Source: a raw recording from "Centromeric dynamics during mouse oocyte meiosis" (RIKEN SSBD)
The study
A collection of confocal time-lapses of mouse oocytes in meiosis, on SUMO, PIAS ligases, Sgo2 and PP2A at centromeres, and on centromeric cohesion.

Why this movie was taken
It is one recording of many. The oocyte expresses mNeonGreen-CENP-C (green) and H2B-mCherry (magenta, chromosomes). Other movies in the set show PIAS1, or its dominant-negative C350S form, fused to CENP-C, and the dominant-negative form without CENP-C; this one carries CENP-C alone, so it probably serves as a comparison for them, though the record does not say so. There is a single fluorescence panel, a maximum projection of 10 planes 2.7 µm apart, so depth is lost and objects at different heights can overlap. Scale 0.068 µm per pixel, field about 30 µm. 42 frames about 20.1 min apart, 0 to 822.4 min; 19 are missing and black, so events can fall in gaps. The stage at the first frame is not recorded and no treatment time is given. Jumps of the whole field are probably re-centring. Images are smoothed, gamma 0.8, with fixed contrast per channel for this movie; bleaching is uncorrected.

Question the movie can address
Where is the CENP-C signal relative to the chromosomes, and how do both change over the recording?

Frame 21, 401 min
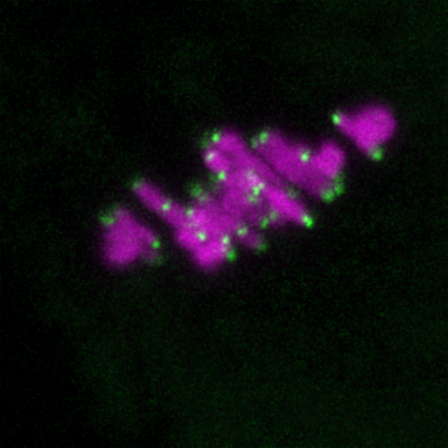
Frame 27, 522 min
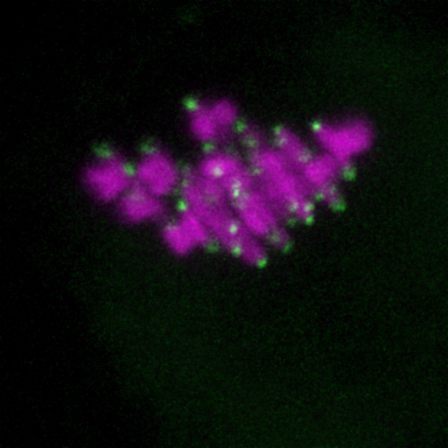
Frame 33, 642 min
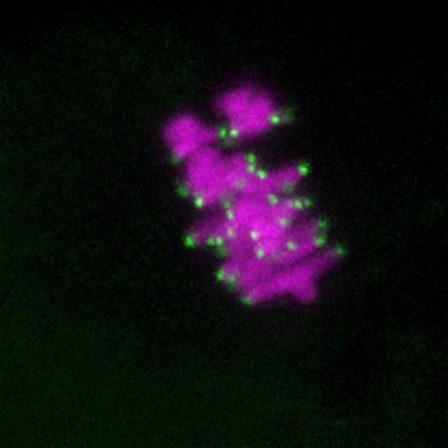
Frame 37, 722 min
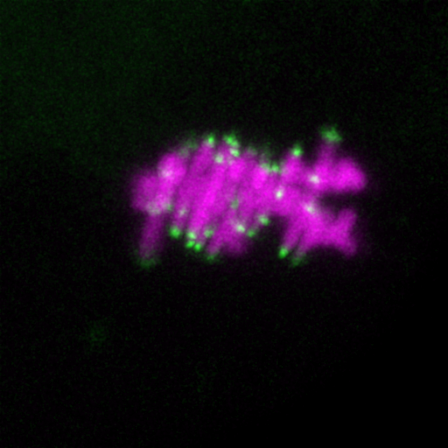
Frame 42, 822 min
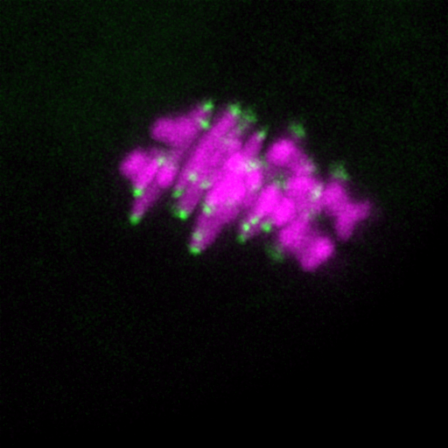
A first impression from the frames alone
The spindle may approach the cortex side-on, with one plate end rather than one pole facing the margin. Seen: at 421-522 min the stretched bivalents slant in roughly the same direction as the nearby dark margin. At 822 min the rods and the margin again both slant roughly alike, and an end of the plate points toward the margin. Plate and margin turn together between 582 and 722 min, so this relation seems to persist. Established: a mouse meiosis I spindle normally migrates along its long axis with one pole leading, so its plate ends up roughly parallel to the cortex. Inference: this spindle may be lying parallel to the cortex, so closeness to the margin need not mean normal migration, and abnormal orientation could go with the failure to divide. The notes treated closeness alone as expected. The margin is faint and the view is a projection, so confidence is low to moderate.

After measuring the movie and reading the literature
Spindle lies roughly side-on to cell edge late
In this one mouse egg cell the chromosome rods, which should mark the direction of the division spindle, lie close to alongside the nearest visible cell edge only in the last two hours, and a similar side-on view came before division in two of four sister recordings.

Three tests this idea needs could not be run: the three-dimensional spindle angle, a microtubule label, and a landmark to tell a turning spindle from a rolling cell. What follows is the projected angle of chromosome rods.

A mouse oocyte normally moves its first meiotic spindle to the surface pole first. The reader suggested that in this oocyte, with no division recorded, the spindle lies along the surface from 421 min on.

Which boundary is the surface? The faint CENP-C background has an inner step and an outer line where signal vanishes. In L20, which has transmitted light, the outermost green contour follows the oocyte edge and inner steps lie in the cytoplasm. Here the late inner step runs along the chromosomes, so I used the outer line; that it is the membrane is inferred. Using the inner step would give 49-61° late instead of about 20°.

A line filter, tested on synthetic rods and rods marked by eye, was compared with the outer edge over up to twelve settings. In 3 of 3 readable frames at 722-822 min the rods are 18-22° from parallel. In 4 of 4 at 501-582 min they are 64-86°, nearer pole-first, though the first two are weak. The angle is 42° at 642 min, so the relation changes. At 421-461 min the rods are 39-53° from a dim edge and the outer edge is barely in view. The nearest visible margin also moves round the field, so the cell or view turns.

All 4 measured companions have side-on frames. L10 and L20 show no division; L10 leaves the posture for 82-85° and still does not divide, while L20 goes from pole-on to side-on, as here. L26 (PIAS1-CENP-C, 18-30°) and L2 (one frame, 3°) later divide. So side-on frames alone do not mark failure. A long side-on phase could still matter: the two dividers had shorter or less extreme ones. The projection could produce these views if nearer cortex lay above or below; the main plate stays long and narrow, which argues for an in-plane axis, but L10 and L20 may be tilted.

The record is silent on spindle angle, and the paper was not found. Non-perpendicular first-meiotic spindles near the cortex are already reported in untreated oocytes (PMC6168559). What is left is a projected angle changing over hours.

My reading: a probably ordinary, changeable posture in the last 100 min, overextended to earlier frames. Its cause, and any link to the missing division, are untested.

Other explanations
1. Projection effect: nearer cortex may lie above or below, so a spindle side-on to the visible margin could be pole-on to cortex out of view. Not excluded; about 20%. It can mix with the best explanation.
2. Wrong boundary: explains much of the 421-461 min claim, since the prominent dark edge there is mostly the inner step. It is less likely late, where the inner contour hugs the chromosomes, but the outer edge is the membrane only by analogy with L20.
3. Abnormal orientation linked to failure to divide (the reader's idea). Side-on frames: 3 of 3 oocytes with no recorded division and 2 of 2 that divided, so presence alone does not separate them. The two dividers had shorter or less extreme side-on phases (1 frame; 18-30°), so an effect of duration is untested. About 8%.
4. Uneven illumination: the edge changes side of the field and is sharp and curved. About 2%.
5. Normal pole-first migration throughout: fits 501-582 min, not 722-822 min. About 5%.

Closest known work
Nearest: PMC6168559 (opened). Mouse MI spindles are mostly perpendicular to the cortex at anaphase onset, but non-perpendicular ones (θ > 10°) occur in untreated oocytes, mean midzone-to-cortex distance 7.1 µm (n = 14) against 23.8 µm (n = 16), and they divide, some nearly symmetrically. Same: non-perpendicular MI spindle close to the cortex (here 10-12 µm from plate centre). Differs: theirs is at anaphase onset with microtubules labelled; here a long metaphase, 2D, no division seen. Left as new: only a description of the projected angle changing over hours. It cites Elbaz 2010 (not opened) among views that a parallel MI spindle rotates 90° after anaphase.
PMC8448345 (opened): MII spindle held parallel, rotating at anaphase II; MI spindle relocates to the nearest cortex. Differs in stage.
PMC3179692 (opened): MII rotation by cap protrusion and furrow. Differs in stage.
PMC3690527 (opened): Cdc42 activity with a parallel MII spindle. Differs in stage.
PMC7341875 (abstract only): MI spindle length and post-anaphase speed; its abstract does not mention angle.

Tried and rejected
A structure tensor on the red channel gave low coherence (0.02-0.26) and was replaced. The plate's long axis alone was rejected as the spindle axis because it is 5-89° from the rods across movies. The inner background contour was rejected as the margin; it would give 49-61° late. End-on or low-order views (L2 frame 24, rod order 0.11, limits -64 to +39°; L20 frame 59, limits -30 to +46°) were not relied on. Main frames 18-25 were not scored against the outer edge, which is out of or barely in the field. Presence of side-on frames as a mark of oocytes that fail was tested and not supported (5 measured oocytes).

